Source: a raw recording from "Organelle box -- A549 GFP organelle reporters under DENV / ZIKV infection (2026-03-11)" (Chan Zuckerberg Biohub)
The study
Live A549 human lung adenocarcinoma cells, each well carrying one GFP-tagged organelle marker, were imaged in 3D every 6 h on a spinning-disk confocal in two uninfected wells, one Dengue-virus well and one Zika-virus well. With this marker there are 18 uninfected, 9 Dengue and 9 Zika fields.

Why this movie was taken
It is one uninfected control field (well B1) of a systematic collection, a baseline for the infected wells; it was not chosen for any event. Left: GFP-tagged MAP1LC3B, a marker for autophagosomes, as a maximum projection that may not span the whole cell depth, gamma 0.7, fixed contrast, brightest parts may saturate. Right: label-free phase of the same field, one plane, reconstructed from brightfield. Scale 0.353 µm per pixel. There are only 4 frames, at 0, 6, 12 and 18 h after the first; filming began a few hours after virus was added to the infected wells. Cells can move, divide or detach unseen between frames. No nuclear, membrane or infection channel is shown, and bleaching, drift and focus are uncorrected. Fields of one well may overlap and are not independent replicates.

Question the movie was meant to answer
Without virus, how is the MAP1LC3B signal distributed within and between cells, and do it, cell shape or cell coverage change over 18 h?

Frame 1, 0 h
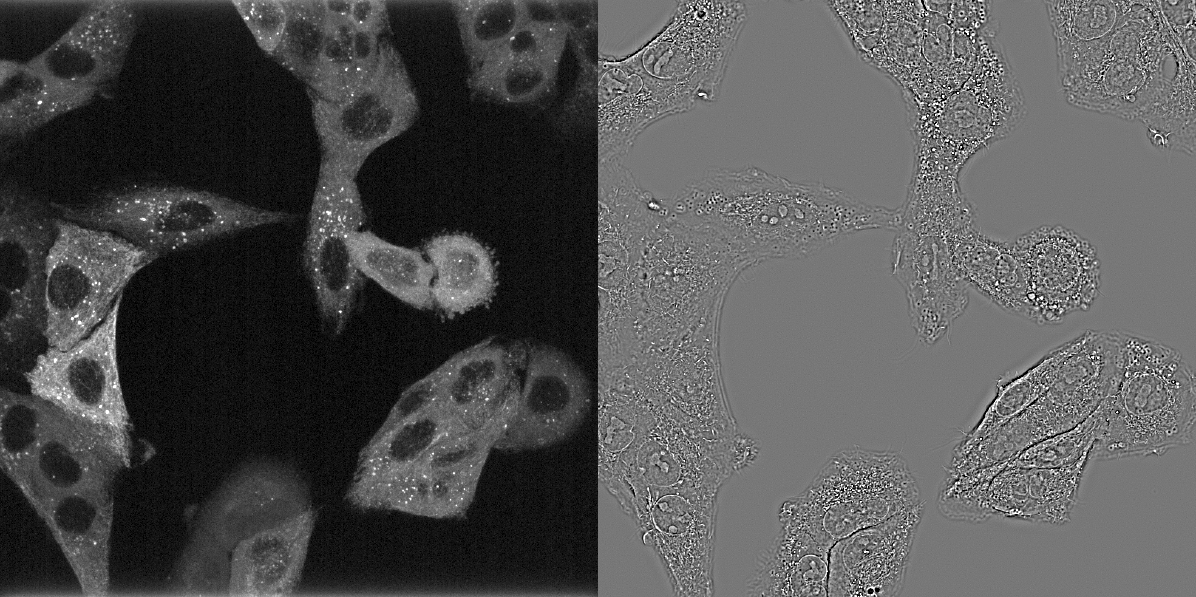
These uninfected A549 cells, epithelial-derived lung cancer cells, are running autophagy at a basal level. LC3B normally exists as a soluble cytosolic pool; when a cell builds an autophagosome, it attaches LC3B to lipid on the growing membrane, concentrating the GFP tag into a punctum. After fusion with a lysosome, acid quenches GFP and the inner LC3B is degraded, so puncta reflect the balance of formation and clearance, not flux. Dengue and Zika are known to alter this pathway, and this field helps define how much it varies without virus.

Most LC3B here is diffuse in the cytoplasm, with nuclei darker, and puncta are superimposed in very uneven numbers. One elongated cell in the central chain has many bright puncta crowded on one side of its nucleus, and the spindle-shaped cell whose tip reaches the chain does the same, with about four in five of its puncta within 15 µm of the nuclear centre. Microtubules probably gather autophagosomes there, near lysosomes. The chain cell just above has few. Diffuse brightness also differs between adjoining cells, probably through reporter expression and cell thickness.

The cells form spread, contacting islands separated by bare substrate, leaving room to migrate and divide. One rounder cell, studded with short surface protrusions, abuts a compact partner; they could be recent daughters respreading, but rounding from stress or weak attachment is also possible. Their less dark nuclei may partly reflect cytoplasm projected over them.

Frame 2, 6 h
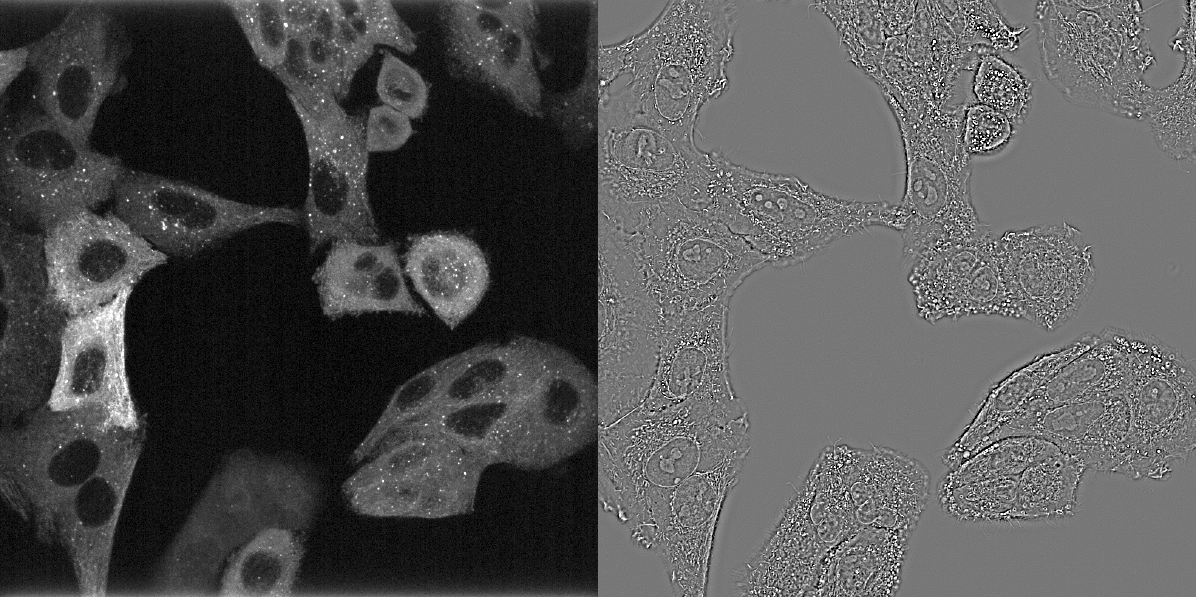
Division and respreading reshape the population while basal autophagy turns over. Two small, compact cells now lie pressed together against the central chain, each with a small, irregular dark nucleus and very few LC3B puncta. They are very probably sisters reforming nuclei at the end of mitosis. Both are packed with dense phase granules, as was a chain cell beside this spot at 0 h that is no longer there; it is their likely mother, although the division was not caught. The rounder cell and its partner have spread, from roughly 420 to 550 and 375 to 630 µm². The partner is now broad and angular, while the other is still rounded; respreading after division or recovery from weak attachment both fit.

LC3B puncta fall in some cells and rise in others, with no clear change across the field. The spindle-shaped cell, still tethered to the chain, keeps most puncta beside its nucleus, including a tight bright knot, but has about a third fewer (roughly 45 to 30). Clearance outpacing formation could explain this, as could focus or projection depth. The chain's lowest elongated cell, if it is the same one, has moved up the chain; its dense crowd has loosened into a similar number of scattered puncta, which looks more like redistribution than loss. The brightest left-hand cell has narrowed but covers almost the same area, while its diffuse signal has risen by about a third. More reporter or a different sampled depth could explain this, so it need not mean more autophagy.

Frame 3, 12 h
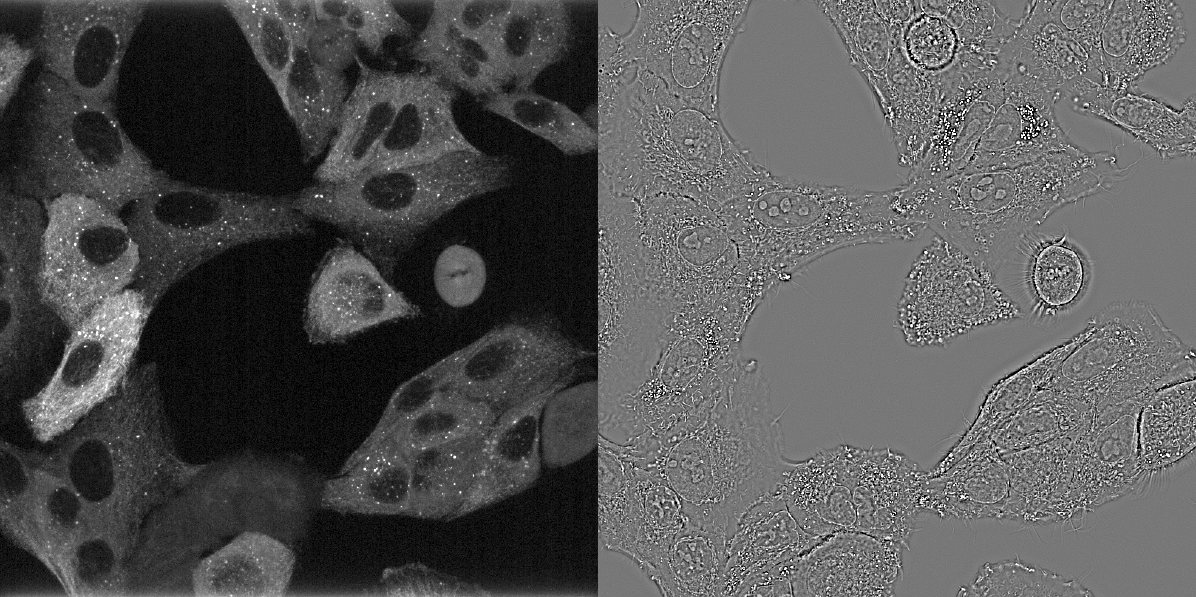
The uninfected population is still cycling. The clearest case is the cell beside the triangular one, which has rounded up and is held by retraction fibres. Its GFP-LC3B fills the cell except for a thin dark bar, probably the metaphase plate: without a nuclear envelope, soluble LC3B mixes throughout but is excluded from packed chromosomes. It shows almost no puncta. In other cells, autophagosome synthesis is repressed from mitotic onset [PMC7138195], although rounding also thickens the diffuse haze. A rounded cell at the edge of the lower-right island likewise has no dark nucleus and no clear puncta, so it is probably mitotic too; the one in the upper chain may be, but neighbours overlap it. The metaphase cell stands where the earlier rounder cell was. If it is that cell or its partner, that cell was unlikely to be newborn at 0 h, since A549 cells usually need about a day per cycle.

The compact sisters have probably respread where they stood: a broad, closely joined pair now has two elongated nuclei and the same dense granules, massed on the outer side of each. Its puncta are more frequent, as expected if autophagosome formation resumes after division. Elsewhere, cells spread and migrate, narrowing gaps and linking islands.

The spindle-shaped cell has a similar number of puncta, but they have dispersed as it broadened: only about half remain within 15 µm of the nuclear centre, against four in five before. Puncta remain plentiful in the triangular cell and lower-right island, arguing against a sustained field-wide collapse.

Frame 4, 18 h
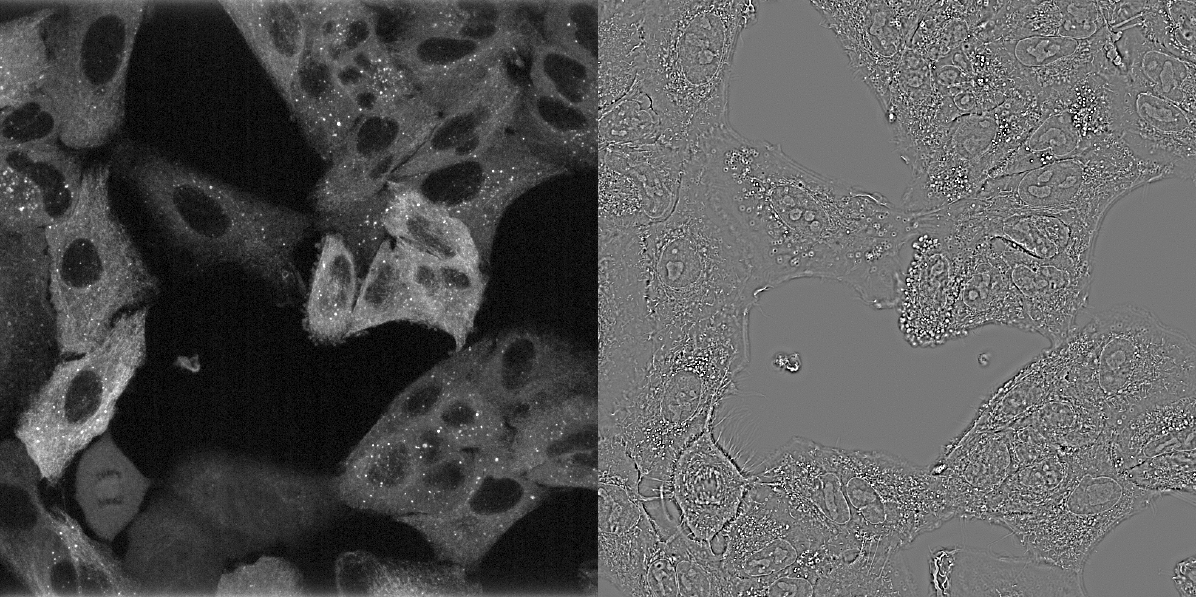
Division and respreading keep reshaping this uninfected population, with little further change in LC3B puncta per covered area. A cell in the lower-left island is now in mitosis: two parallel bars about 10 µm apart exclude GFP-LC3B, probably chromosome sets separating in anaphase. It again shows almost no puncta, so the puncta-poor mitotic state has another clear example.

The metaphase cell has left its position. A bright, spread group now lies beside a narrow, rough-edged cell that is probably the former triangular cell, since it carries the same coarse granules along its rim. The group likely includes the daughters. Its two small, closely set dark areas fall within one indented nuclear outline in phase, so they are probably one lobed nucleus or one crossed by overlying cytoplasm. The group then holds three nuclei, one more than a single division supplies, so a neighbour joined or a second cell divided. At the edge of the lower-right island, two elongated nuclei lie side by side where the rounded cell was, consistent with completed division; the rounded upper-chain cell has also gone.

The central group now bridges toward the lower-right island, though large gaps remain. Puncta persist in many interphase cells, very unevenly, while the spindle-shaped cell dims and keeps only about half the puncta it had at 12 h. The upper bright left-hand cell has dimmed by over a quarter as its area grew by nearly a third, which fits thinning. The lower one has dimmed similarly without spreading, so reporter level, bleaching or focus must also contribute.

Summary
These uninfected A549 cells ran basal autophagy while they migrated, spread and divided. LC3B moves between a soluble cytosolic pool and autophagosome membranes, where it concentrates as puncta that disappear once lysosomes quench GFP and degrade inner LC3B. At 0 h most signal was diffuse, with puncta crowded beside the nucleus in some cells, including the spindle-shaped one, and sparse in others. By 6 h two compact, granule-filled cells, very probably new sisters, had appeared at the chain, a rounder cell and its partner had spread, and the spindle-shaped cell had fewer puncta, still near its nucleus. At 12 h those puncta had dispersed, the sisters had probably respread, and one rounded cell had a probable metaphase plate excluding GFP-LC3B. At 18 h another cell had two parallel bars, probably anaphase chromosomes, and spread cells, likely including daughters, lay near the earlier metaphase cell. Spreading, migration and probably division linked islands, although large gaps remained. Unwatched six-hour intervals leave lineages and autophagosome turnover unresolved.

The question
The movie answers this partly. All four frames show mainly diffuse cytoplasmic LC3B, darker interphase nuclei and uneven puncta. Diffuse brightness also varies between neighbours, probably through reporter expression and thickness. Individual cells change their puncta, most clearly the spindle-shaped cell. Across the field, detected puncta rose from about 500 to 600, but cell-covered area rose faster, so puncta per covered area fell by roughly a fifth, mostly by 12 h, while typical diffuse signal changed by about a tenth. Three other uninfected fields also ended with lower densities at the same setting, so such drift can occur without virus; spreading, bleaching, focus or turnover could cause it. Cells round for mitosis and respread, and coverage rose in every interval, from a little over half the field to about four-fifths. One field without a flux measurement cannot show whether autophagic activity stayed constant or set the well's baseline.

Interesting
1. The probable metaphase (12 h) and anaphase (18 h) cells, and a rounded cell at the edge of the lower-right island at 12 h, have almost no puncta; interphase patches of similar size usually held about six, though roughly one in eight held none. In other cells, autophagosome synthesis is repressed in mitosis, and LC3 puncta are a poor test because they can outlast their formation by about 30 minutes [PMC7138195]. I am moderately confident of the pattern but not its cause. Imaging every few minutes with a DNA marker and an early marker such as ATG13 or WIPI2 would test this.

2. The spindle-shaped cell's puncta lay near its nucleus at 0 and 6 h, dispersed by 12 h and were sparse at 18 h as the cell dimmed. Transport may follow cell shape or nutrient state, but thinning or focus could contribute. Confidence is low to moderate; rapid imaging with a lysosome marker and microtubule disruption would test transport.

3. Dense phase granules fill the compact sisters at 6 h and form tight masses in upper-chain cells at 12 and 18 h. Their relation to LC3B is mixed: one mass at 18 h overlaps a crowd of puncta, another has almost none. They may be lipid droplets, lamellar bodies or lysosomes that have quenched GFP. Identity is uncertain; lipid dye, LAMP1 and an acid-stable tandem LC3 reporter would distinguish them.

